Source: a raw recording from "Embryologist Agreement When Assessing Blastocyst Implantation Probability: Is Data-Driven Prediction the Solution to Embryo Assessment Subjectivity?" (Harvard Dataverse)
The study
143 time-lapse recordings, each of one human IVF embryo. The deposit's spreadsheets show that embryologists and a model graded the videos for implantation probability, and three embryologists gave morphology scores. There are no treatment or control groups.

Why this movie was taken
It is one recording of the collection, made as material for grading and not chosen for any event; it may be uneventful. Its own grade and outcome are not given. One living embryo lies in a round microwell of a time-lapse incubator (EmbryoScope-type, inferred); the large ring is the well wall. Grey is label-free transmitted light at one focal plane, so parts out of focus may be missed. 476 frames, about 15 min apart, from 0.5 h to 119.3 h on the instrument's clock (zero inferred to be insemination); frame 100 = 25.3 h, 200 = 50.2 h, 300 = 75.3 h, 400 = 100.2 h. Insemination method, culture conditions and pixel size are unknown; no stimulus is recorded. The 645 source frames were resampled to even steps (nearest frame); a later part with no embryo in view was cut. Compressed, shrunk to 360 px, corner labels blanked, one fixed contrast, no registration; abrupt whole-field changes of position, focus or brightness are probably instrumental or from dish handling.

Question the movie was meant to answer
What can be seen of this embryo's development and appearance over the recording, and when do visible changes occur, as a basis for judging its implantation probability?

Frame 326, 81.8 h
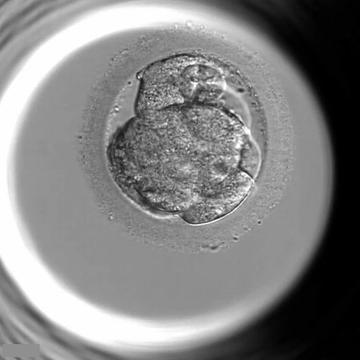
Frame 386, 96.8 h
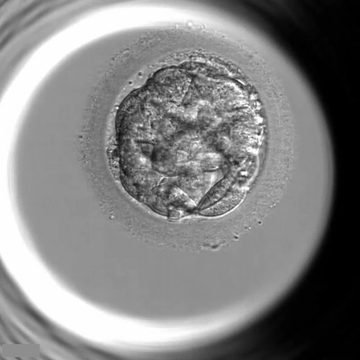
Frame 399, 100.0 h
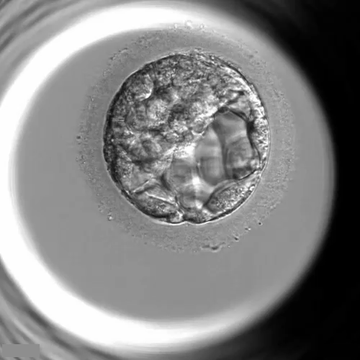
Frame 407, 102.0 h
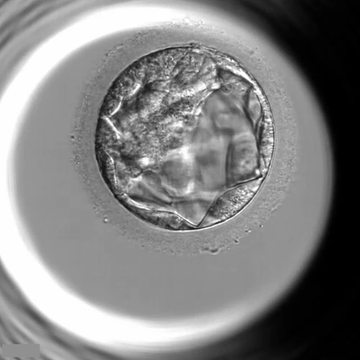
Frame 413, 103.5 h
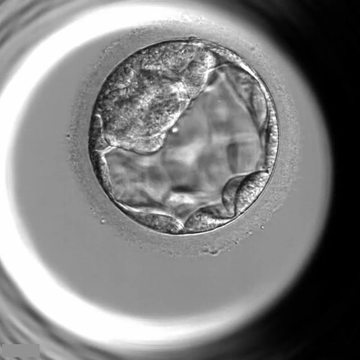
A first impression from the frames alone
The cavity opens where cells had repeatedly failed to stay joined. Seen: a broad cell stands apart at the lower right at 78.5 h, thin-walled clear bulges line the right side at 81.8-85.3 h, a knob emerges at the lower right at 92.0 h, and the dominant cavity opens beside the thin cell there at 96.8-98.8 h. Established: in mouse embryos, fluid can open a lumen by separating cell contacts, favouring weaker ones. Inference: the last or most weakly integrated cells may have set the cavity site and hence the opposite inner-cell-mass side; the early clear bulges could be local fluid accumulation many hours before overt cavitation.

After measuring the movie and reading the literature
Embryo's cavity opened where loose cells had been
In one human embryo the fluid cavity first opened on a side where outer cells had stood apart, but cells stood apart on at least three other sides too, the early cell could not be followed, and none of three other embryos clearly repeated the pattern.

Two tests that the first reader's claim needs went against it or could not be completed. The lower-right cells could not be tracked from 77 to 99 h, and of three other embryos viewed, none clearly repeats the pattern and one shows the opposite. Adhesion and fluid content cannot be tested in this video.

Most of the described events are real in this one embryo. A broad cell appears at the lower right at 78 h and within 15 minutes contracts to a folded, rounded mass, possibly dividing. Clear thin-walled bulges follow on the right and upper right. At about 92 h a thin rim cell rounds into a knob and respreads by about 94 h. By 97.3 h a smooth cavity is present just inside that cell: the smooth fraction of the right/lower-right sector rises to 5.2% at frame 388 and 12.5% at frame 394, with other sectors at most 0.6% in frames 380-394. Yet at frame 378 the lower-left sector was slightly smoother (1.4% against 0.4%), and it reached 4.3% at frame 396, so the opening may not have been confined to one site.

The link between events is weak. At 87.8-89.0 h the lower-right sector holds only empty space in the focal plane. Before that, surface texture shifted counter-clockwise by about 17-30 degrees depending on sector, without agreeing as a rigid roll. So the 78 h cell cannot be identified with the 92 h knob. A single focal plane could itself make a cell vanish and return. Nor was the sector special: cells stood apart at four or more sites, and the largest group, top and upper left, ended on the inner-cell-mass side. The 79-83 h bulges lie on the outer surface and vanish about 13 h before the cavity; a later one at the right margin persists until just before it. Blebs fit better than early cavity fluid, but their content is unknown.

In TEJW_213 the cavity opens away from the loose cells; HKHG_427 is loose all round; UXSC_286 is ambiguous. All were read by eye, unblinded.

Human morulae commonly loosen and re-compact: 59.8% of 281 in the nearest paper opened. Fluid opening of contacts and tension-guided lumen positioning are described for the mouse. I found no paper relating late-loose human cells to cavity angle; the source paper was not available.

Best reading: ordinary many-sided re-compaction whose last visible rim event lay where the cavity opened. That a last-respreading cell marks the site is one sequence in one embryo, untested as cause.

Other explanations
1. Weak-contact rule: the last re-attached cell has weaker inner contacts and fluid opens there (about 15%). For: the 92-97 h sequence, published work that fluid pressure opens cell contacts. Against: n = 1, opposite in TEJW_213, adhesion not measured, the top group does not fit, and small clefts also appear at left and bottom.
2. Flattening rule: the newly flattened outer cell seals or pumps first (about 10%). For: the knob is thin and flat before the cavity. Against: other rim cells flattened too; one focal plane.
3. Clear bulges as early blastocoel fluid (a separate question, under 10%). Against: they lie on the outer surface, the 79-83 h ones are gone about 13 h before the cavity, and the upper-right one is not at its site. For: a later one at the right margin (frames about 368-386) sits near the cavity site up to its opening. Blebs or organelle-poor protrusions fit better; content not measurable.
4. Imaging: one focal plane could make a continuous cell seem to vanish and return, or hide cavities opening elsewhere first. Not excluded. Drift and repeated frames do not explain the events.

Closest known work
Nearest opened: PMC9883889 (passages), human time-lapse: of 281 morulae 59.8% had decompaction and re-compaction, 28.5% of those with decompaction associated with further cell division. Same: loosening, reintegration, link to division. Differs: no cavity-site or angle analysis in the passages read. What is left as new: only the untested angle relation between the last loose cell and the cavity.
PMC10656516 (passages): lipid-vesicle model of hydraulic opening of adhesions; cites Dumortier 2019 (not opened) for blisters at mouse contacts coarsened by surface-tension gradients to position the blastocoel. Same: mechanism invoked. Differs: vesicles and mouse.
PMC6912163 (passages): mouse lumen expansion, vesicle release and microlumens; not cell history.
PMC8096435 (passages): mouse myosin mutants; fluid accumulation is cell-autonomous; not about site.
PMC10772106, PMC13124717 (abstract openings): incomplete compaction and outcome. PMC3088645 (abstract opening): model of the blastocyst axis.

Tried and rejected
Tests the claim needs: (a) tracking of the lower-right cells from 77 to 99 h - failed at frames 347-356, where the cell leaves the focal plane; (b) angle comparison across embryos - only by eye in 3 further movies, 0 clear repeats; (c) adhesion or E-cadherin, and fluid content - cannot be tested in label-free video; (d) several focal planes - not in the deposit.
Failed measurements: texture outline radius counted zona as embryo and is not used; smoothest angle before frame 388 picks out-of-focus tissue; whole-annulus rotation gave many low correlations and was replaced by sectors. The movie is compressed, shrunk, resampled to nearest frame and shows one focal plane without projection or averaging: this cannot create the cell or cavity, but the single plane can create the apparent gap at frames 350-355 and bias the first visible cavity site.
Corrected from my earlier draft: other sectors were not below 1% throughout (lower left 1.4% at frame 378), the roll is not a uniform 30 degrees, and a late clear bulge had been left out.

